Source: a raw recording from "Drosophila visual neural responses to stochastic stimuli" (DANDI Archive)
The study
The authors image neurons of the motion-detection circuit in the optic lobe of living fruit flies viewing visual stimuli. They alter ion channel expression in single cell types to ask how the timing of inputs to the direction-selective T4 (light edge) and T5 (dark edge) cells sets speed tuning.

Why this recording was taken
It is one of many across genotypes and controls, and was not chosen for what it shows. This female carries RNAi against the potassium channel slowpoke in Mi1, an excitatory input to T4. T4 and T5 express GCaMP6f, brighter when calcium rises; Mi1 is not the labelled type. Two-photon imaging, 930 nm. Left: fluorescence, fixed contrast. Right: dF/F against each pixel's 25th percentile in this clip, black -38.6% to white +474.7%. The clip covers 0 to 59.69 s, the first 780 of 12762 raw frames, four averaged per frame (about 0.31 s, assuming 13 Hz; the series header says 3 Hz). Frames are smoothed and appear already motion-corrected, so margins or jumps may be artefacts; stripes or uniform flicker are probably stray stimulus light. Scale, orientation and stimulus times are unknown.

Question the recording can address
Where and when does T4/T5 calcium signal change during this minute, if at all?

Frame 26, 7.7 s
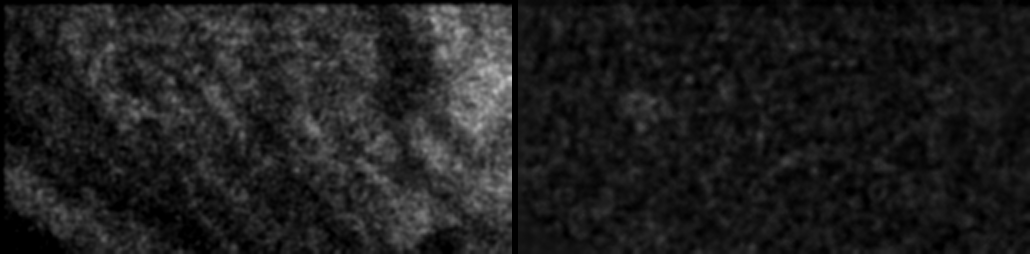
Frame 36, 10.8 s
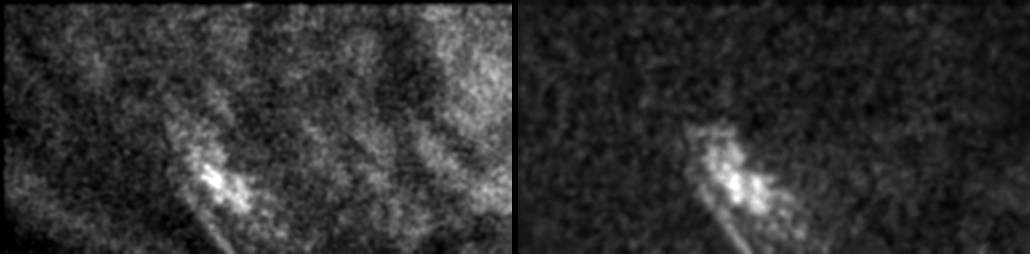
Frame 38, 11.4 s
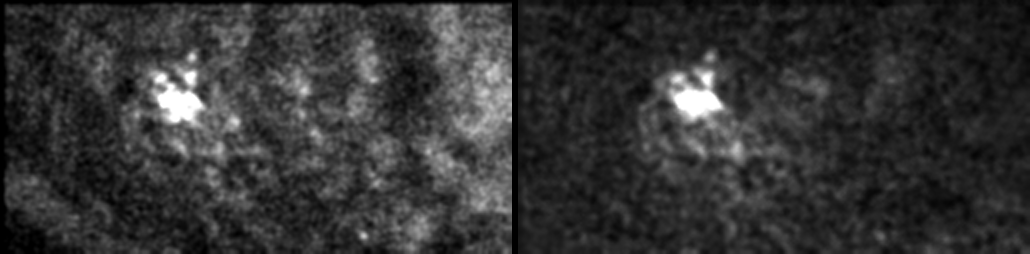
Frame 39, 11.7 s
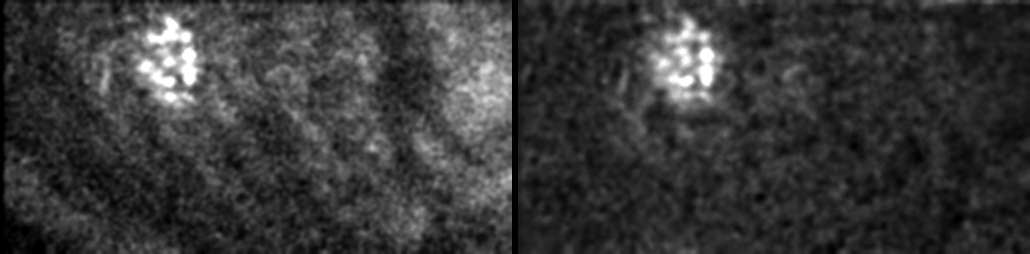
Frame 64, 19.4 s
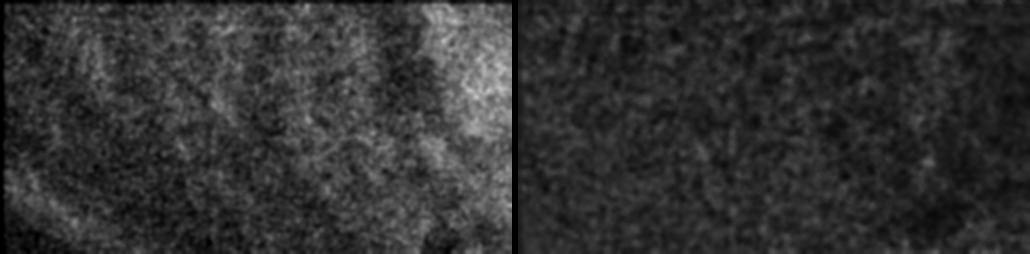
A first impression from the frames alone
A branched neurite keeps strict 24 s timing while the local sweeps shift with direction. The same branched process lights at 7.7-8.3, 31.7-32.3 and 55.7-57.2 s, close to 24 s apart. The sweeps on the same brightening screen begin near 10.2, 32.9 and 58.2 s, so their spacing is uneven because the direction reverses. A small receptive field crossed by edges from opposite sides should shift too, unless it sits midway along the path, and its early timing argues against that. The neurite is therefore more likely driven by the onset itself, by a wide-field signal, or by an early cue the sweeps do not share. Its smooth arms from one node look unlike the knobbed clusters, so it could be a different compartment or an off-target cell in the driver line. That identity is a guess.

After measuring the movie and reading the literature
Thin nerve fibre signals when light edges begin
In one living fly, one thin branched nerve fibre brightened within about 1.5 seconds of the start of each of three moving light edges, two travelling one way and one the other, whereas the nearby motion-sensing terminals lit up later at times that depended on direction.

T4 and T5 terminals map visual space, so a moving edge draws a wave of calcium across them. Three light edges cross here, and the wave runs up, down, then up. Beside the swept neuropil one thin forked process lights in three bouts only, at 7.4-8.3, 32.0-32.3 and 56.0-57.2 s. The event maps agree (0.47-0.70; dark-frame averages reach at most 0.37). Focus-corrected, the events still stand clear of all other frames.

What is missing comes first: no stimulus record, no flash test, no z-stack, and only three onsets in this excerpt. Cause and identity are therefore untested.

Stray stimulus light provides a clock. Its ramps start at 7.0, 31.1 and 55.1 s. The neurite peaks 0.38, 0.90 and 1.21 s later. It follows 3 of 3 light-edge onsets and 0 of 2 dark-edge onsets. 'Strict' is good to about two frames, and the lag lengthens across trials. Only 4 of 195 circular shifts, all near zero, match the onsets as well.

The reader's receptive-field argument can be tested. On a path traversed both ways, an early cell one way is late the other. The neuropil obeys this: its two lags are anticorrelated (r about -0.9) and sum to about 7.8 s. Measured alike, the neurite's sum to 2.0 s by centroid or 1.3 s by peak. Its node is silent when a local cell would be due. A local field inside the path is thus unlikely, resting on a single reverse sweep.

Two readings are left close together: drive by the onset or a wide-field signal (about 45%), and an ordinary local T4 placed where edges begin in both directions (about 35%). Stimulus geometry would decide, and the source paper could not be opened. Amplitudes do not sort by direction, which is weak evidence against the second. An off-target cell remains a guess, as the reader said. A single plane may also merge overlapping fibres.

No other movie of five shows an ON-onset fibre. One fibre in another fly of the genotype lights near two dark-edge onsets, but its lag differs between directions by roughly a second or more depending on the clock, and the mirror-path control fails there. It is a lead, not a repeat.

The nearest paper opened, PMC13211874, shows control T4/T5 hardly respond to flashes and T4 gains onset responses when C2 or C3 is blocked. What is left as new is one process at three edge onsets. Averaging over the full recording would test it.

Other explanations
1) Local field at the place where edges begin in both directions (seam of a periodic or wrap-around pattern). For: an ordinary T4 would give short lags both ways. Against, weakly: amplitudes (forward 170, reverse 272, forward 468) do not sort by direction. Untested because stimulus geometry is not stored. About 35%.
2) Small field inside the path. Against: lag sum 1.3-2.0 s against about 7.8 s for the neuropil; no node signal at the predicted 38.0-38.5 s. About 5%.
3) Focus or motion. Against: focus-corrected events still stand out. About 3%.
4) Stray light. Against: ring-subtracted, branch-shaped, ends while stray light stays high. About 1%.
5) Genotype effect: slowed Mi1 giving T4 onset responses. For: PMC13211874. Against: one fibre, not the population; none in two other flies of the genotype. About 5%.
6) Spontaneous bouts that coincide: 4 of 195 shifts, all near zero, but only three events. About 5%.

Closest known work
Nearest opened: PMC13211874 (passages): control T4/T5 terminals hardly responded to full-field flashes; blocking C2 or C3 made T4 respond strongly to light onset; C2 and C3 are ON-selective without direction preference. Same: T4/T5 calcium, light onset, Mi1 pathway. Different, and all that is left as new: one thin process at edge onset, leading the sweep both ways, rather than the T4 population under flashes.
PMC10522332 (passages): a similar imaging set-up, three screens over 270 degrees, T4/T5 ROIs sorted by light and dark edges; no such neurite in passages read.
PMC10614863 (passages): anatomy of 58 lobula plate tangential neurons including feedback cells; candidates only.
PMC5582866 (passages): T4/T5 respond to local flicker over a few columns; no such fibre in passages read.
PMC5047565 (not opened, abstract): T4/T5 terminals map visual space.

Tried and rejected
Against my reading: lags lengthen over trials by every measure; the two forward events differ 2.8-fold in amplitude; the trace depends partly on focus; the second fly's fibre fails the tight-onset test and its mirror-path control fails, so it no longer counts as a repeat. Its OFF map maximum (8.9) does exceed shifted pairs there (at most 4.3).
Comparing the neurite's half-rise sum (0.7 s) with neuropil centroid sums was unequal; replaced by centroid-to-centroid and peak-to-peak. At the loosest threshold a neuropil-wide selection has a minimum sum of 1.28 s, equal to the neurite's value and probably the neurite itself (not checked); its 5th percentile is 7.1 s.
Fixed windows for all movies were replaced by each movie's fitted clock; fits in rec_15982696 and rec_15982847 are poor. Small ON-onset maxima in rec_15982847 (5.6, null up to 6.0) and rec_15983111 (4.9, null up to 4.1) are not branched fibres.
First-second brightening (z 2.6 at 0.3 s) could be a laser-onset response; not used.
Processing: four-frame averaging limits timing to 0.31 s and smoothing blurs arms, but neither can create three branch-shaped bouts at onsets. A single plane cannot trace the process, and overlapping fibres could be merged into one 'branched' shape. The excerpt holds 780 of 12762 raw frames, hence three onsets.

